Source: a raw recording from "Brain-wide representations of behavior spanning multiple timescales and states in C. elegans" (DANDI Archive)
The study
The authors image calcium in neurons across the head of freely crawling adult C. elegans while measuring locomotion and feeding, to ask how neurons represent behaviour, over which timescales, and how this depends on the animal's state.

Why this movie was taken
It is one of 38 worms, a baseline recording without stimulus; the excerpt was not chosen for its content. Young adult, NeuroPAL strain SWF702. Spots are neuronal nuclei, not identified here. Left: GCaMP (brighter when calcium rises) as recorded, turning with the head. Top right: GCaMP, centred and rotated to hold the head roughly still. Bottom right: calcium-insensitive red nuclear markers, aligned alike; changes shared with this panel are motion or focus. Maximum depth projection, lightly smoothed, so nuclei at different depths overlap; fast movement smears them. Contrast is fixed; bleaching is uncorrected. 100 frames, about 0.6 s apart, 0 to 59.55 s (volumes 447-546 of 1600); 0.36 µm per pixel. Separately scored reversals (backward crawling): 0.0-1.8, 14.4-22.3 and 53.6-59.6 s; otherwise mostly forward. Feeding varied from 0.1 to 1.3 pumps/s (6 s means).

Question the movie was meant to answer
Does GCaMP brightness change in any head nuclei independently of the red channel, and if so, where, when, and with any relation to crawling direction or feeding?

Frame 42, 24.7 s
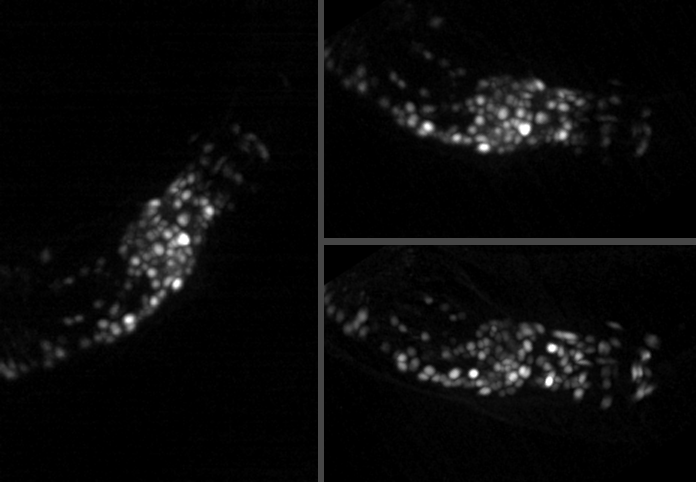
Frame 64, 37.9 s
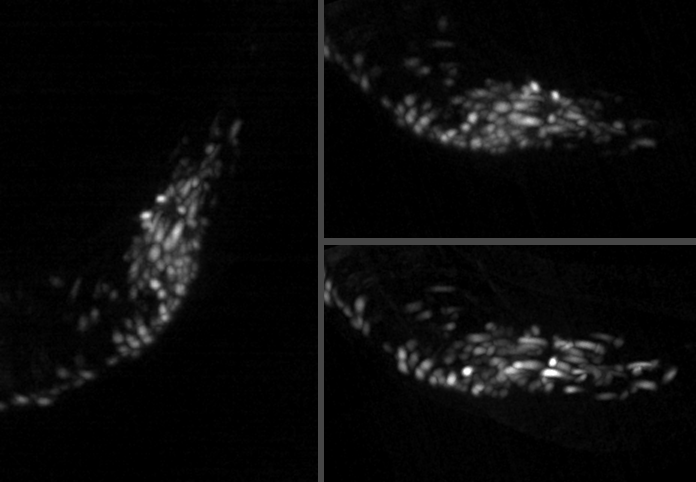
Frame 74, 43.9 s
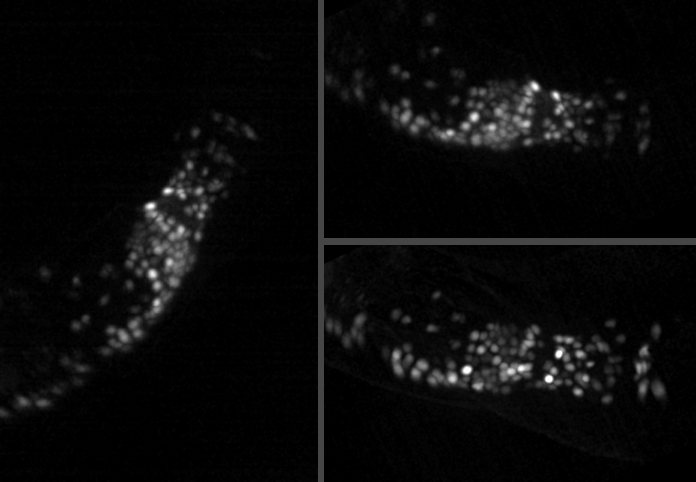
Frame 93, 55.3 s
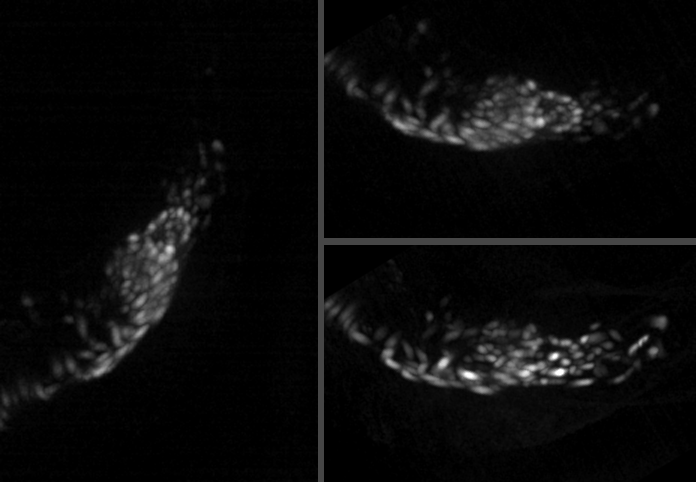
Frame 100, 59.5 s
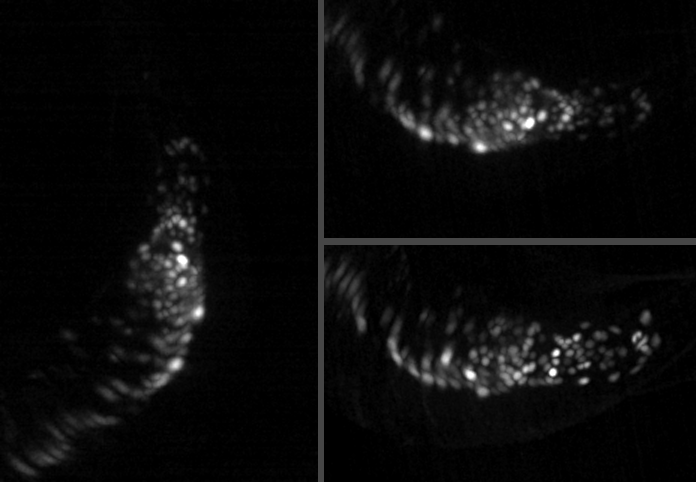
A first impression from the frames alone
A dorsal nucleus ahead of the ring ramps during the run and is brightest just before a reversal. Seen: this nucleus is modest at about 29-30 s, stands out by 35.5-37.3 s, stays bright afterwards, is the most prominent cell at 52.3 s, and is much dimmer at 54.1 s. A nucleus in a similar place also stands out at 13.8 s, about 0.6 s before the second reversal and about 12 s into the first run, although tissue smears there. Inference: it may track time since the run began or approaching run termination, rather than simply forward crawling. Its place just ahead of the ring would suit a dorsal ring motor neuron such as RMED, but this is a guess.

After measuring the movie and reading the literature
Worm nerve cell brightens slowly during forward runs
In one crawling worm, a nerve cell on the upper side of the head brightened gradually over about 15-20 s of one long forward run, rose in a step during a shorter run, and dropped within seconds at each reversal; whether it truly peaks just before backing up could not be settled because a neighbouring cell overlaps it then.

Crawling worms switch between forward runs and reversals, and many head neurons follow the switch. The first reader picked a dorsal nucleus just ahead of the nerve ring gap, saw it ramp through a run, and thought it brightest just before a reversal.

The decisive tests, cell identity and alignment over all runs, cannot be done with these files. What is seen comes from one worm and two complete runs.

The slow rise is real in one of the two. I followed the nucleus (D2) by eye in 94 of 100 frames. It rises from about 350 units at 23 s to 800 at 40-45 s (rank correlation 0.945 to 44 s), while red at that spot has no trend and tissue GCaMP falls slightly. In the shorter run it is flat, steps up at 9.6 s and is flat again. It falls at both reversals entered.

The late peak is not secure. At 52.3 s D2 is clipped and merged with a neighbour, which was already the brighter of the two at 50.5-51.1 s; depth projection very likely made that peak. Clean frames decline after the plateau, but they end before the last 1.6 s, and a seemingly separable frame at 53.5 s reads about 690-700. The last seconds therefore stay open.

As to meaning, a model with slow charge (12-18 s) and fast reset (1-2 s) fits D2 much better than a symmetric one, and D1, a bright dorsal nucleus behind the gap, shows no such gain. D2 reaches similar levels 8-12 s into both runs, and passed the first run's end level about 22 s before the second run ended. This favours time spent crawling forward over approach to run end. It is an inference: the short run does not fit one exponential, and agreement in the first seconds is loose. Feeding rises at 36 s together with D2's sharpest jump, so feeding or arousal may contribute, although D2 already climbs at 24-36 s while mean pumping is steady.

In three other worms a similarly placed nucleus was brighter forward than backward, and one of seven sampled runs showed a nominal rise. Without identity this is not replication.

The nearest paper opened is on RID, which rises over about 10 s of forward movement and falls at reversal; it may be our D1. RME neurons are linked to forward movement and head bending, and RMED is a guess for D2 from position. The source paper could not be opened; its record says it studies several timescales of behaviour coding. What may be new is a slower dorsal cell with separate charge and reset times. I rate it a modest case of a known kind, to be tested on the deposited, identified traces with feeding and head angle as covariates.

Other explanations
1. Forward drive scaled by feeding or arousal, 25%: pumping rises from 0.4 to 0.8-1.3/s at 36 s, as D2 jumps 561 to 752. Forward plus forward x pumping beats symmetric forward (R2 0.791 vs 0.767, BIC 833 vs 838), but not the asymmetric forward model (BIC 804). D2 already rises at 24-36 s while mean pumping is steady at 0.4/s (rho 0.84, n=18; clean 0.85, n=16; red -0.06), and the run 1 step precedes the pumping rise. Pumping is known only as 6 s means, so not excluded.
2. Overlap of D2 and D3 in projection: about 85% likely to cause the frame 88 peak; about 10% as the whole ramp, because separable frames show it.
3. Tissue-wide brightening, focus, bleaching: 2%; tissue GCaMP falls about 200 to 175 while D2 doubles.
4. Head bend (the published RME signal): 3% for the ramp; detrended rho -0.35 (p=0.13) and -0.26 (p=0.15), crude bend measure with no positive control, so modest tuning remains possible.
5. Approach to run end: 5-10%; no common end level (about 550-590 vs 690 or more), and decline after the plateau in clean frames, but the final 1.6 s are unresolved and only two run ends exist.

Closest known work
Nearest opened: PMC5120884 (passages), RID activity rises in forward movement, typically peaking about 10 s after the velocity rise, and falls at reversal. Same: slow forward build-up in a dorsal head neuron, fall at reversal. Left as possibly new: a second, slower dorsal nucleus ahead of the ring with separate rise and fall times, in one worm.
PMC4854516 (passages): RMED/V calcium follows head bending; RMED cell body dorsal. No run-length ramp in passages read.
PMC13661047 (passages): RME cluster tied to forward state; stimulus experiments.
PMC7014571 (passages): slow forward/reverse brain cycle; RMED in synchrony with SMDD in immobilised worms.
PMC13277833 (passages): neurons integrating aversive stimuli over seconds to minutes; different input and cells.
PMC8570696 (passages): RIM lengthens runs; no matching ramp in passages read.
PMC8439659 (not opened, abstract only): decoding locomotion from populations.

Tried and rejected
Corrected on re-check: an earlier statement that both D1 and D2 fall in about 2 s (D1 took 5.6 s at the last reversal), and that no other worm showed a rise (1 of 7 runs did, uncorrected). Pumping alone: R2 0.35, rejected. Symmetric leaky integration: fits D2 clearly worse than asymmetric. Bleaching/focus: rejected. Head bend as cause of the ramp: weak. Approach to run end: not supported, not fully excluded.
Could processing make it? Maximum projection can merge D2 and D3 and very likely made the last peak; it could also add some of D3's light to D2 late in the run (D3 also brightened late), so the plateau height is uncertain. Rigid alignment affects position, not brightness. Display clipping flattens D1 in run 1 and D2 at frames 69, 71, 72 and 88. The excerpt holds only two complete runs. Red at D2 often includes a brighter neighbour, so D2/red is secondary. Searches with RMED terms found no run-duration ramp.

